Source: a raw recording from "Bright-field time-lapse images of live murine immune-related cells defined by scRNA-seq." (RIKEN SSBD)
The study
The depositors filmed single live mouse cells, then isolated them with an automated cell picker and assigned each a type by single-cell RNA sequencing. One set covers three cell lines (T cell, leukemia, hematopoietic progenitor), the other primary blood CD4+ T, CD8+ T and B cells.

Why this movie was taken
It is one of many recordings pairing a cell's appearance over time with its sequenced type; it was not chosen for a particular event. This cell was typed as the leukemia line; the three lines were apparently imaged as a mixture (inferred from the file name). Single panel, greyscale bright field, one focal plane, Nikon Ti2-E inverted microscope, 20x objective. There is no reporter: brightness is optical contrast and depends on focus. 30 frames, 1 min apart, 0 to 29 min; no frames dropped or averaged. The field is a 32 x 32 µm crop, enlarged 4x from 100 x 100 px (0.08 µm per pixel as shown; no added detail), with fixed contrast. The crop appears re-centred on the cell in each frame, so travel cannot be measured and surrounding objects may shift. No treatment or control is recorded; medium, temperature and substrate are unknown.

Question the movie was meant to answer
What do the shape, outline and internal texture of this cell look like over 29 min, and do they change?

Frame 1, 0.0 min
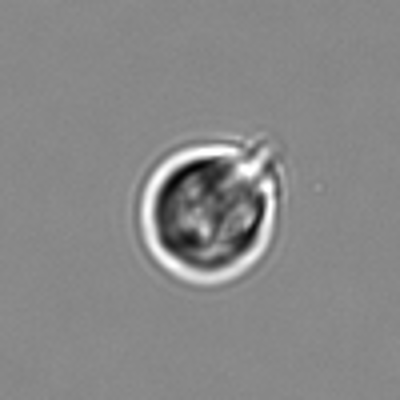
This is a single mouse leukemia cell, a blood-lineage cell that normally grows in suspension without firm attachments. In such cells, a contractile actin-myosin cortex beneath the plasma membrane pulls the body toward a sphere, and local actin assembly or cortical weakening lets the surface push out as ruffles, uropod-like tails or blebs. The nucleus typically fills much of the volume, leaving mitochondria, vesicles and other organelles in a thin surrounding cytoplasm. With no label or treatment, the recording probes how steady this surface and interior are over half an hour in a cell whose identity was set by sequencing.

The cell now looks intact and under cortical tension: its body is nearly round, about 10 µm across, with a smooth, sharply refracting edge around most of the circumference. It is also polarised, because at one pole a short, strongly refracting projection and small folds interrupt that edge. This could be a uropod-like tail or a cluster of ruffles, though a bleb or adhering debris is possible; its movement should help decide. The interior is heterogeneous, with patches that probably reflect nucleus and organelles, but focus shapes this texture and no nuclear boundary can be assigned confidently.

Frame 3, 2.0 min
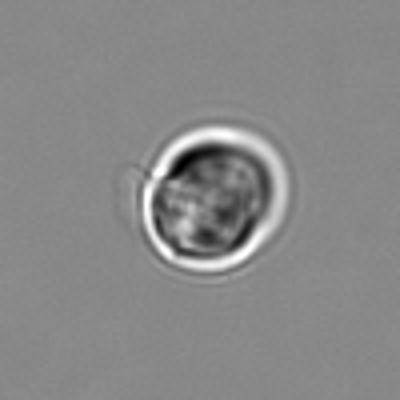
The cell is remodelling its surface within a minute or so, without committing to one stable pole. The projection is no longer visible at 1 min, when the edge is almost closed, gently angular, and marked only by a small bright irregularity on another side. By 2 min a notch interrupts a third part of the margin, beside a faint, thin veil extending beyond the cell body. So little contrast suggests a thin sheet, probably an actin-driven ruffle or lamella, although a shallow bleb is possible.

This weakens my earlier idea of a lasting uropod-like tail. Short-lived protrusions, pushed out by local actin assembly and withdrawn by the contractile cortex, fit better. Rolling of a loosely attached cell could also carry one structure around the edge or out of focus, and the internal patches are rearranged too, so rotation or focus probably contributes. The body stays similar in size and nearly round, so the changes so far are mostly local.

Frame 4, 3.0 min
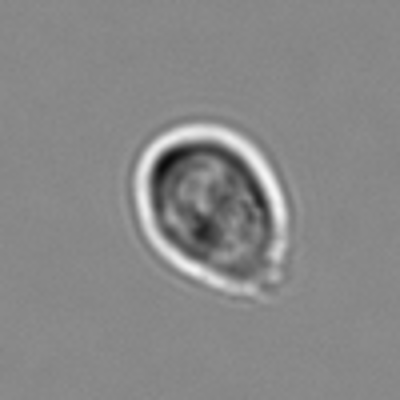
The cell has changed from a near-sphere to a teardrop within a minute, so the remodelling now involves the whole body, no longer mostly local patches of surface. One end stays broad and smooth, while the other tapers to a ragged tip where the refracting edge breaks into small beads and folds. The earlier veil and notch, roughly opposite this tip, are gone.

This shape suggests polarisation. Cortical contraction and flow could be drawing out a uropod-like rear, or actin assembly could be pushing out a ruffling front; re-centring hides the travel that would tell them apart. A tip held by a weak attachment, or a tapered cell tipping into side view, could also look like this. My doubt about a uropod-like tail was therefore premature, though persistence is still untested. The narrow end has lower-contrast texture, probably because cytoplasm fills it while the bulky nucleus stays in the broader part.

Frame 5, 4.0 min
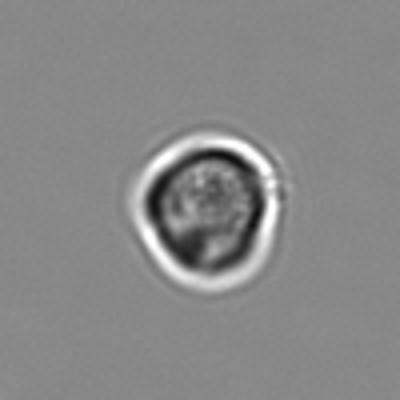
The cell has pulled its drawn-out end back in within a minute and is compact again, so the teardrop was a brief shape and not a stable polarity. Cortical actomyosin contraction, perhaps with release of a weak attachment at the tip, would round the body this fast. The long axis shortens from roughly 16 to 12 µm including the bright rim, and the outline becomes nearly round but still gently angular, as if tension is uneven around the cortex. The smaller projected area and stronger edge contrast fit a taller, rounder cell, though an end-on view of the taper or a focus shift could do the same.

Surface activity persists as a small beaded break with a faint fringe outside it, about a quarter of the way or less around the margin from the old tip. It may be the tip's remnant carried by rotation or a new ruffle. A finely granular, rounded region now fills much of the interior and is probably the nucleus, with a darker patch to one side.

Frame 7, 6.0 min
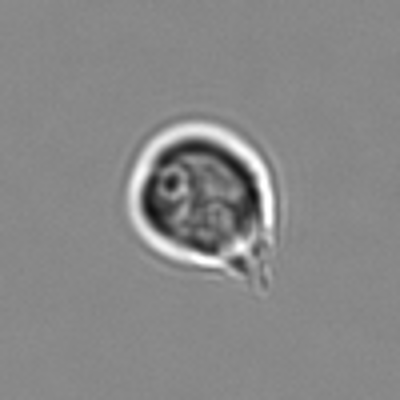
The cell has polarised again, twice in two minutes and with different structures, so its shape keeps cycling between rounding and protrusion. By 5 min it pushes out a smooth, blunt lobe about 4 µm wide, joined to the body by a neck. The lobe lies on the same side as the beaded break at 4 min, which may have marked a weak or active patch of cortex. Its smooth outline suggests a bleb-like protrusion filled by cytoplasm under cortical pressure, though actin could also push it out.

By 6 min that lobe is gone, and a ragged, folded tail extends roughly 80° around the margin while the body has rounded up. The tail could be the lobe collapsed into surplus membrane and carried round by rotation, or a separate uropod-like rear like the 3 min tip.

A ring-like inclusion about 2 µm across now lies opposite the tail, probably a vesicle or vacuole brought into focus. The granular region has given way to patches, so my nuclear assignment at 4 min remains uncertain.

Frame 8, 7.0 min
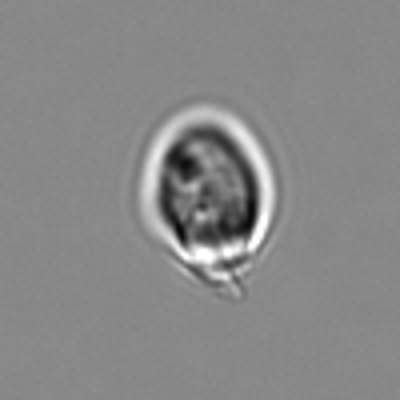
The cell keeps its polarity for at least a minute, the first time a tail has clearly lasted from one frame to the next. The ragged tail stays roughly opposite the dark-centred inclusion, and both turn about 20° in the same direction, so the cell probably rotated in plane carrying its front-rear axis with it. This partly restores the uropod-like reading, although an attached tether or debris still fits.

The body has also lengthened along that axis, from nearly round to an oval about 13 by 11 µm including the bright rim. Cortical contraction squeezing the flanks could do this, and the broader, folded tail base may be surplus membrane gathering there. The edge opposite the tail is softer and dimmer, which could mean a thinner, spreading front or simply a tilted cell.

The inclusion has lost its complete ring while keeping its place, so focus or tilt probably changed its look, and a vesicle or vacuole remains plausible.

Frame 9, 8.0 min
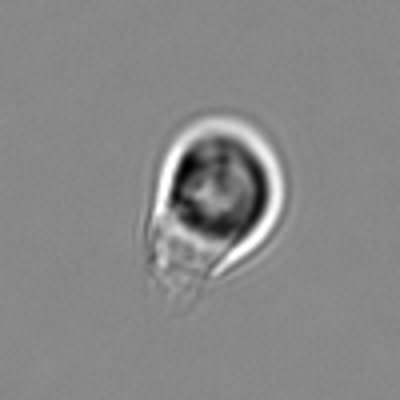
The cell keeps this protrusive pole for a second minute and enlarges it, so the polarity is now more than a brief shape. What was a short, folded tail has become a broad, low-contrast extension, roughly 5 µm wide and 5 µm long, with a ragged outer edge. The dense body behind it rounds up, shortening from about 10 to 8 µm inside the bright rim. Cortical contraction could be pressing cytoplasm toward this pole while actin assembly spreads it, with the bulky nucleus probably kept in the body.

A broad, thin, mesh-textured sheet fits a ruffling leading lamella at least as well as a uropod, which in other leukocytes is usually narrower and thicker. My 7 min guess that the opposite, softer edge was the front may therefore be backwards. A stretched attachment or a tilted cell remains possible. The protrusive pole has also swung about 35° around the cell, and the dark-centred inclusion can no longer be identified confidently.

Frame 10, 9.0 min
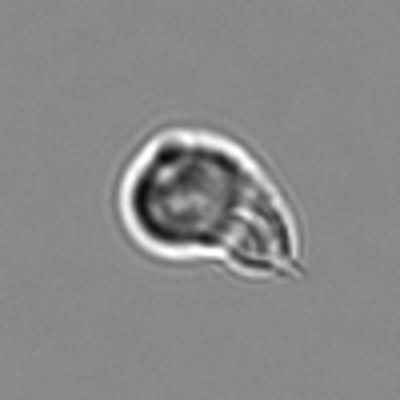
The cell stays polarised for a third minute, but its protrusion changes from a ragged, open-edged veil into a thicker, tapered extension. This now has a refracting edge along both flanks and ends in a fine spike about 2 µm long, stretching the whole cell to roughly 16 µm. Such a form fits a uropod-like rear pulled out by cortical contraction, with a retraction fibre or membrane tether at its tip, so my 8 min preference for a leading lamella looks weaker. A folded ruffle seen from another side remains possible, since the protrusive pole has swung about 80° and the cell has probably rotated.

Curved bands inside the extension suggest membrane folds, and an indentation on one flank marks its junction with the body. The body holds a rounded, granular region about 6-7 µm across, probably the nucleus kept out of the narrower end. Away from the tail, a small bulge beside a shallow notch hints at local cortical weakening or buckling.

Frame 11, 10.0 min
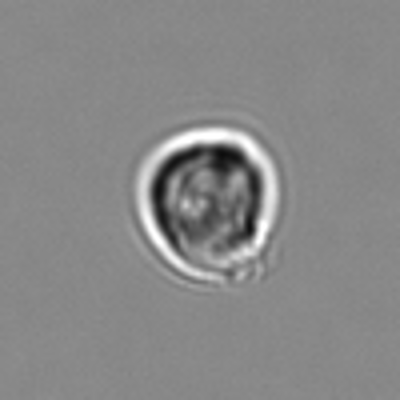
The cell has drawn its tail back into the body within a minute, ending about three minutes of elongated polarity. Its length falls from roughly 16 to 12.5 µm including the bright rim, leaving a slightly egg-shaped outline. The body widens only slightly inside the rim, from about 8.5 to 9 µm. That is compatible with the tail's cytoplasm flowing back in, but too small to rule out an end-on view of the tail, especially since focus affects the apparent edge. Cortical actomyosin contraction, perhaps with release of a tether at the spike, could do this.

The retraction seems incomplete: a beaded, folded cluster about 3 µm wide interrupts the edge within roughly 30° of the old tail. It is probably surplus membrane gathered at the same pole, much like the remnant after the 3 min teardrop, so the polar site may outlast the elongated shape. The rounded granular region has given way to streaks and bright patches, so its identity as nucleus stays unconfirmed. The small bulge and notch are gone.

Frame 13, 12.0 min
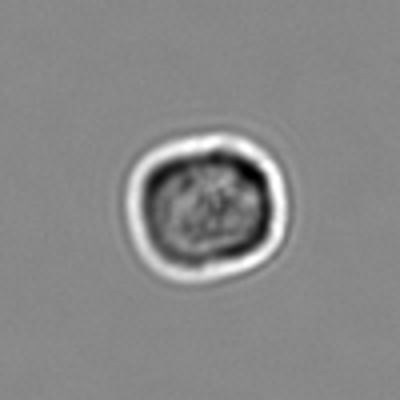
The cell finishes absorbing its old tail and returns to a compact, apolar state, with a continuous cortex around the whole visible margin. Retraction goes in steps: at 11 min the folded cluster has shrunk to a small bead and a shallow irregularity, about 40-60° further around the edge, and by 12 min the rim is closed. Cortical contraction probably flattened the surplus membrane into small folds or took some inside, though the remnant could have rolled above or below the focal plane. The polar site I suggested might outlast the tail is therefore visible for only a minute or two.

The cell is not a perfect sphere: its outline is a rounded box, about 13 by 12 µm including the rim, perhaps because cortical tension is uneven. A rounded region about 7 µm across, partly outlined at 11 min, gives way to fine granularity filling much of the interior. It is plausibly the nucleus, but rotation or focus could produce this change.

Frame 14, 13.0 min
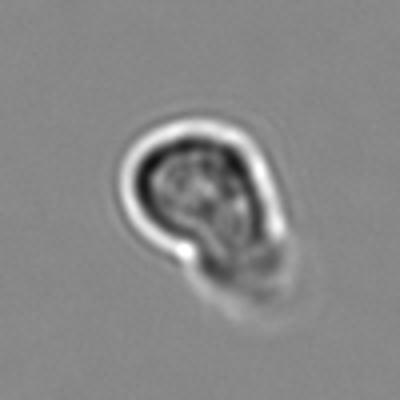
The cell leaves its compact state within a minute and polarises again, with its largest protrusion so far. From a closed margin at 12 min, it has pushed out a broad, low-contrast lobe about 7-8 µm wide and 7 µm long, stretching the whole cell to roughly 19 µm. The body narrows inside the rim from about 10.5 to 9 µm, as expected if contracting cortex drove cytoplasm into the lobe.

The strongly refracting edge stops abruptly at both shoulders, one marked by a bright bead, and the lobe beyond has only a faint, rounded margin. It is probably thin, which favours an actin-driven lamella and revives my 8 min reading; growth of at least 0.1 µm/s is compatible with that. A large bleb could form as fast, and tilt or defocus could also weaken the edge. Internal texture and a curved band run from the body into the lobe's base, suggesting continuous cytoplasm and a fold at the neck, though no nuclear boundary is clear.

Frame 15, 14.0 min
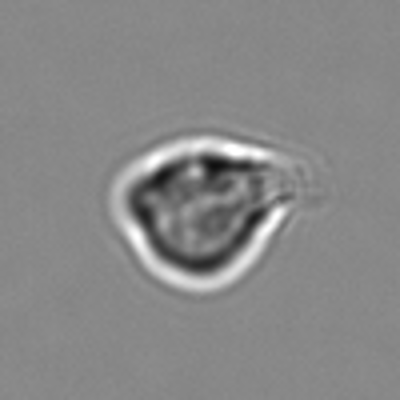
The cell has pulled in most of its large lobe within a minute but stays polarised, unlike the full rounding at 12 min. The lobe, 7-8 µm wide at 13 min, is replaced by a tapered end that opens through a gap of about 3-4 µm into a faint, finely folded fringe roughly 3 µm long. The body behind it has widened slightly, from about 9 to 9.5 µm inside the rim, as might follow if cortical contraction drew cytoplasm back and left thin surplus membrane at the pole. Either a folding lamella or a collapsing bleb would look like this, so the lobe's origin stays open.

The protrusive pole has swung about 80°, which could be rotation or a new protrusion replacing the old one. The body is now lopsided, with one flank bulging, the other flatter, and a blunt corner opposite the fringe, suggesting uneven cortical tension or a tilted cell. A rounded, partly outlined region fills the bulging side and could be nucleus; a small bright spot, possibly a vesicle, lies beneath the flatter flank.

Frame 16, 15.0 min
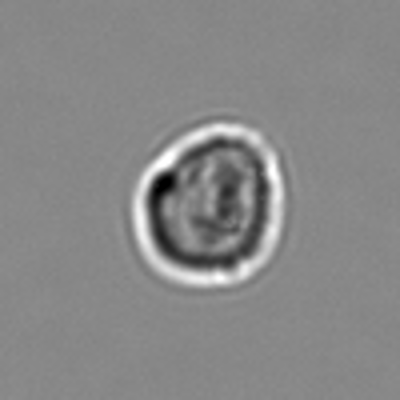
The cell finishes withdrawing its protrusion and rounds up with a closed cortex, ending the large-lobe episode after about two minutes. The fringe and taper visible at 14 min are gone. Overall length falls from roughly 17-18 to 13 µm including the rim, while the body widens inside the rim to about 9.5-10.5 µm, as expected if cortical contraction returned cytoplasm to it. This repeats the 12 min recovery, so even the largest protrusion was reversible, with no sign of lasting damage.

Recovery leaves small surface defects: a beaded notch about 85° around from the old pole and a slight kink nearer to it, probably surplus membrane still being folded in. Elsewhere, one flank is flattened and ends at a bend with a very dark patch about 1.5-2 µm across beneath it. This could be a cortical indentation, or a vesicle or granule; it may even be the bright spot from 14 min at another focus. Rounded, mottled texture fills the interior and is plausibly nucleus, but its darker patches cannot be identified.

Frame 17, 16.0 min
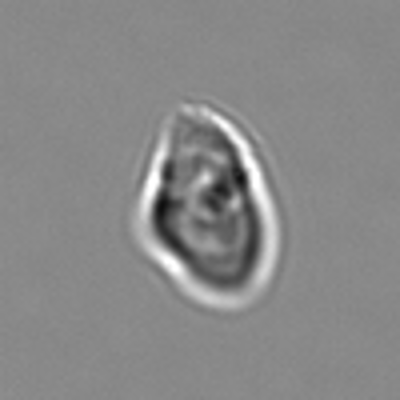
The cell leaves its rounded state within a minute and polarises again, so the 15 min recovery was another pause in the cycle. It stretches from about 13 to 16-17 µm including the rim and narrows to about 8-9 µm inside it. Squeezing by cortical actomyosin could push cytoplasm toward one end, though a loosely attached cell tipping onto its side would look similar.

The new taper ends in a small beaded tip, and its edge is weaker along one side, much like the 3 min teardrop and unlike the wide, faint-edged lobe at 13 min. It lies nearly opposite the beaded notch of 15 min, so that leftover fold did not visibly seed this pole unless the cell rotated.

Dark patches line both flanks where the taper meets the body, perhaps marking a constricted neck. The single very dark patch is no longer distinct, which weakens the idea of a stable granule. Another flank has become slightly concave, suggesting uneven tension. Paired dark patches remain near the cell's middle, sharper than before, but whether they are nuclear or cytoplasmic is unclear.

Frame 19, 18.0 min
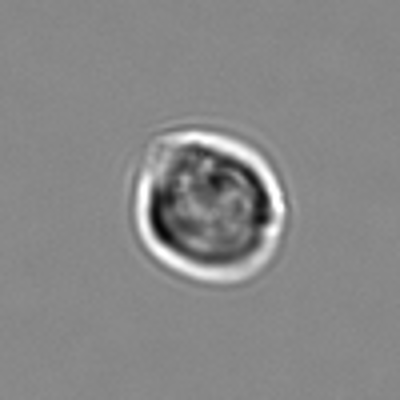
The cell withdraws its taper and rounds up again, this time over two minutes and with a remnant still at the edge. By 17 min the body is nearly circular, and the beaded tip has opened into a gap about 4 µm wide, fringed by fine, ragged streaks. By 18 min the gap has shrunk to about 2-3 µm of low-contrast mesh, and the cell is about 12 µm across including the rim. Cortical contraction probably drew cytoplasm back faster than surplus membrane could fold in, as after the 9 min tail, though a lamella seen from its end could look similar.

At 17 min, strong bands and a very dark patch crossing the taper's base suggest folding there; they fade by 18 min. A separate small notch with a dark patch then marks the far flank. It and the gap have moved apart around the edge, so simple in-plane rotation cannot explain both if that patch is the one seen at 17 min.

A finely granular, rounded region at 17 min is plausibly nucleus, but curved streaks replace it.

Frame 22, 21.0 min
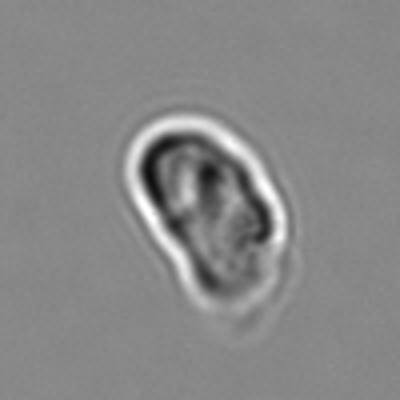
The cell starts another protrusive cycle, building from a small cap to full elongation in about three minutes. At 19 min it is still nearly round, but a thin, ragged-edged cap sits between two dark shoulders, and the earlier gap is gone. One shoulder lies close to the 18 min notch, which may have been an early edge of this pole. By 20 min the pole is a ragged opening about 6 µm wide, with a bright bead and flared folds.

By 21 min the cell reaches about 17 µm and narrows to roughly 8 µm inside the rim. Shallow indentations, no more than about 0.5 µm deep and offset along the two flanks, set off a blunt, granular lobe with a faint veil beyond it. This suggests cortical squeezing drove cytoplasm into the lobe while actin spread its thin edge, though a bleb or tilt remains possible. The pole swings by up to about 90° between frames, so rotation probably contributes.

A round, dark spot about 2 µm wide appears opposite the cap at 19 min, then becomes indistinct. It revives a vacuole or large vesicle as an explanation for earlier dark inclusions, but focus could create it.

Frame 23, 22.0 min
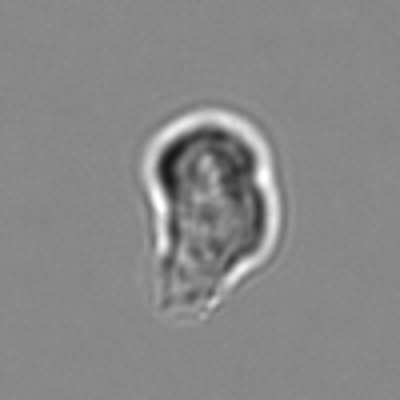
The cell stays fully elongated for a second minute, but its protrusive pole changes form. The length remains about 17 µm, while the blunt, rounded lobe becomes a tapered end with an opening about 3-4 µm wide. The refracting edge stops short on one flank and breaks into small beads on the other, with dark-speckled folds and a thin fringe between them. A ruffling, thin-edged front would look like this, as would surplus membrane gathering as the lobe begins to withdraw. The axis has swung roughly 30°, so rotation or tilt may contribute.

One flank now curves in by about 0.6 µm, some 9 µm from the rounded end; the opposite flank has only a slight kink, with a bulge beyond it. If this is the 21 min indentation of that flank, it has shifted about 2 µm away from the protrusive pole. Actomyosin waves that travel to the rear squeeze some swimming cells in this way, as in Drosophila fat body cells (PMC12148041). Separate cortical contractions or rolling could also explain it. Granular texture continues past the indentation, so cytoplasm is probably continuous there; no nuclear boundary is clear.

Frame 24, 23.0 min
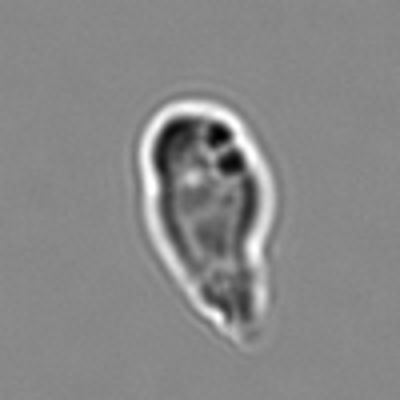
The cell holds its polarity for a third minute and stretches further, from about 17 to 20 µm, the longest so far. The ragged opening seen at 22 min was therefore not an early sign of withdrawal. The body's greatest width hardly changes, staying near 8 µm inside the rim, while the projected area grows by about a sixth. The added length is thus not visibly paid for by squeezing; the cell may be flattening, or lying more fully side-on. The protrusive pole is now a tapered extension with strong edges along most of both flanks. Only a faint veil about 2 µm long projects beyond, so the pole could be a thickening front with a thin actin-driven margin or a uropod-like rear being drawn out. The axis swings only about 20°.

The flank indentation is now barely resolved, about 5 µm from the rounded end, after roughly 11 and 9 µm in the two previous frames. That fits one constriction moving rearward, though rolling could mimic it. The other flank curves in about 13 µm from the rounded end, near last minute's shoulder of the opening, as if the pole had extended past it.

Two sharply defined dark bodies, each about 2 µm wide, now lie near the rounded end. They strengthen the vacuole or large-vesicle explanation for the 19 min spot. Rotation or focus probably revealed them, though rapid formation, as by macropinocytosis, is possible.

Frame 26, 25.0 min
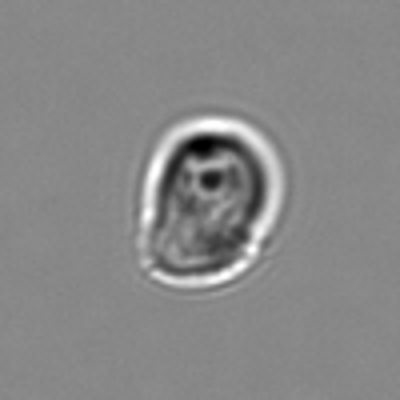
The cell ends its longest polarised episode by broadening the protrusive pole, then drawing it in and sealing it within two minutes. At 24 min the tapered extension has become an opening about 8 µm wide, with ragged folds and a veil reaching about 2 µm beyond. This fits a ruffling, thin-edged front better than a narrow uropod, though collapsing membrane remains possible. By 25 min length has fallen from about 20 to 13.5 µm including the rim and the body has widened slightly inside it, as if cortical contraction returned cytoplasm. The axis changes little, so in-plane rotation explains less here than earlier.

A smooth, refracting cap now closes the pole between two notches about 8 µm apart, probably the shoulders of the old opening. The thin margin apparently withdrew and thickened there, although bleb-like refilling is possible.

Two dark bodies, still roughly 2.5-3 µm apart near the rounded end, are probably the 23 min pair, one inside a bright ring and one against the cortex. Their persistence favours vesicles or vacuoles over passing focus effects; a roll about the long axis could have shifted them toward the midline.

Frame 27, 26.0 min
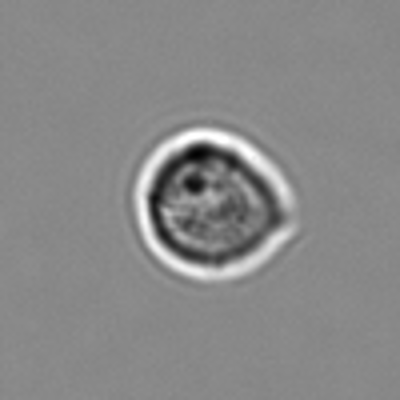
The cell finishes rounding at its old pole but is already drawn toward a small point elsewhere, so it has not returned to an apolar state. The cap's two notches are gone and its margin is smooth, probably because cortical contraction folded in the remaining surplus membrane. Length along the old axis falls from about 13.5 to 12 µm including the rim, while the cell widens across it from about 11.5 to 13 µm.

Two rather straight flanks now converge on the point, where the refracting edge fades over about 1 µm. This could be a weak attachment or tether pulling on the cortex, or a new taper starting. It lies about 35-40° from the nearer old notch.

The dark pair is probably the same, still about 2.5 µm apart, which further supports vesicles or vacuoles. The line joining them turned roughly 25° the opposite way from the notch-to-point shift, so simple in-plane rotation of that notch is unlikely; local reshaping or tilt fits better.

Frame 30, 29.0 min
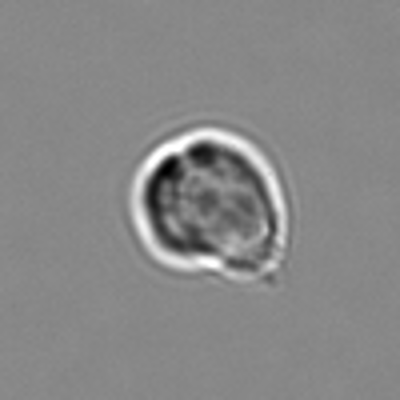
The cell rounds up, then polarises again, so the recording ends mid-cycle. The point of 26 min is gone by 27 min, when the cortex closes around an almost round body about 12 µm across. The dark pair is still there, about 3 µm apart, one inside a bright ring and one against the cortex, so it has outlasted a full collapse from elongated to round; this further favours vesicles or vacuoles. By 28 min a ragged opening about 5 µm wide, crossed by folds, appears on the side where the point had been. The point may therefore have marked a primed site, though identical orientation is not assured.

By 29 min the cell is about 14 µm long, and a blunt, beaded lobe with one pinched flank lies roughly 45° around. The dark bodies nearly merge at 28 min; at 29 min two dark patches about 3 µm apart flank a notch. If they are the same pair, its midpoint has moved only about 10° around the cell, but the line joining it has turned some 35-50° in the same direction as the pole. Rolling and remodelling of the pole could both contribute, and shading beside a cortical indentation would look similar.

Over 29 min the cell repeatedly changes shape and recovers without visible lysis or division. Bleb versus lamella, front versus rear, and nuclear position remain unresolved.

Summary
This leukemia cell alternates between a compact, rounded state and a polarised one. Cortical actomyosin tension probably rounds it, while local actin assembly or pressure-driven flow pushes out one pole; no label tests either. It starts nearly round with a folded projection (0 min), forms a brief teardrop (3 min) and a necked lobe (5 min), then carries a changing tail through 6-9 min and absorbs it by 12 min. A broad, faint-edged lobe appears within the next minute (13 min) and is withdrawn by 15 min, followed by another taper at 16 min. The longest episode builds from 19 min, elongates the cell by 21 min, peaks near 20 µm at 23 min and closes at 25 min. After rounding at 27 min, the cell ends with a new beaded lobe (28-29 min). The body is about 9-10.5 µm wide inside the rim when rounded and about 8 µm at 21-24 min, consistent with cytoplasm moving between body and protrusion, although width does not track length in every step. Re-centring hides travel, so whether these cycles drive migration is unknown.

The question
The movie answers clearly that shape and outline change, repeatedly and reversibly. The cell is nearly round at 0, 12 and 27 min, oval with a ragged tail at 7 min, broadly lobed at 13 min and elongated at 21-24 min. Its outline is mostly smooth and refracting, but is interrupted at active poles by beads, folds or thin veils. It answers only partly for internal texture. The interior stays mottled or granular and its patches rearrange, but rotation and the single focal plane could cause much of this. Paired dark bodies at 23-27 min are the most persistent internal feature; no nucleus is certain. Three other leukemia-typed cells in the dataset also reshape repeatedly, but one stays mostly round with ruffles, one alternates much like this cell and one stays polarised, so the exact pattern is not typical of the line.

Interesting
1. Polarity recurs without settling. Length peaks return about 2-7 min apart, which could reflect an excitable actin or contractility system. Stochastic actomyosin waves cause alternating elongation and rounding in swimming Drosophila fat body cells (PMC12148041); whether they act here is untested. Recurrence is clear, but a regular rhythm is not, given few cycles and one-minute sampling. Faster imaging of F-actin and myosin reporters for an hour or more, with Arp2/3 or ROCK inhibitors, would test this.

2. Protrusion form varies, from a thin broad lobe (13 min) to tapered, spiked tails (9 min). The cell may switch between lamella, bleb and uropod-like modes, or one structure may be seen from different angles. Confidence in separate modes is low, partly because blebs typically expand within 10-30 s and retract over 1-2 min (PMC4632591), too fast for one frame per minute. Three-dimensional imaging with membrane and actin labels would help; early blebs should lack cortical actin.

3. Two dark bodies stay about 2.5-3 µm apart at 23-27 min, possibly to 29 min, and may be vesicles or vacuoles. Confidence is moderate to 27 min and low at 29 min, when a cortical notch could mimic them. Another leukemia-typed cell carries one similar small dark body through most of the second half of its recording, so such bodies are probably real organelles. Focal stacks with fluid-phase dextran and LysoTracker would distinguish macropinosomes, acidic vacuoles and surface folds.

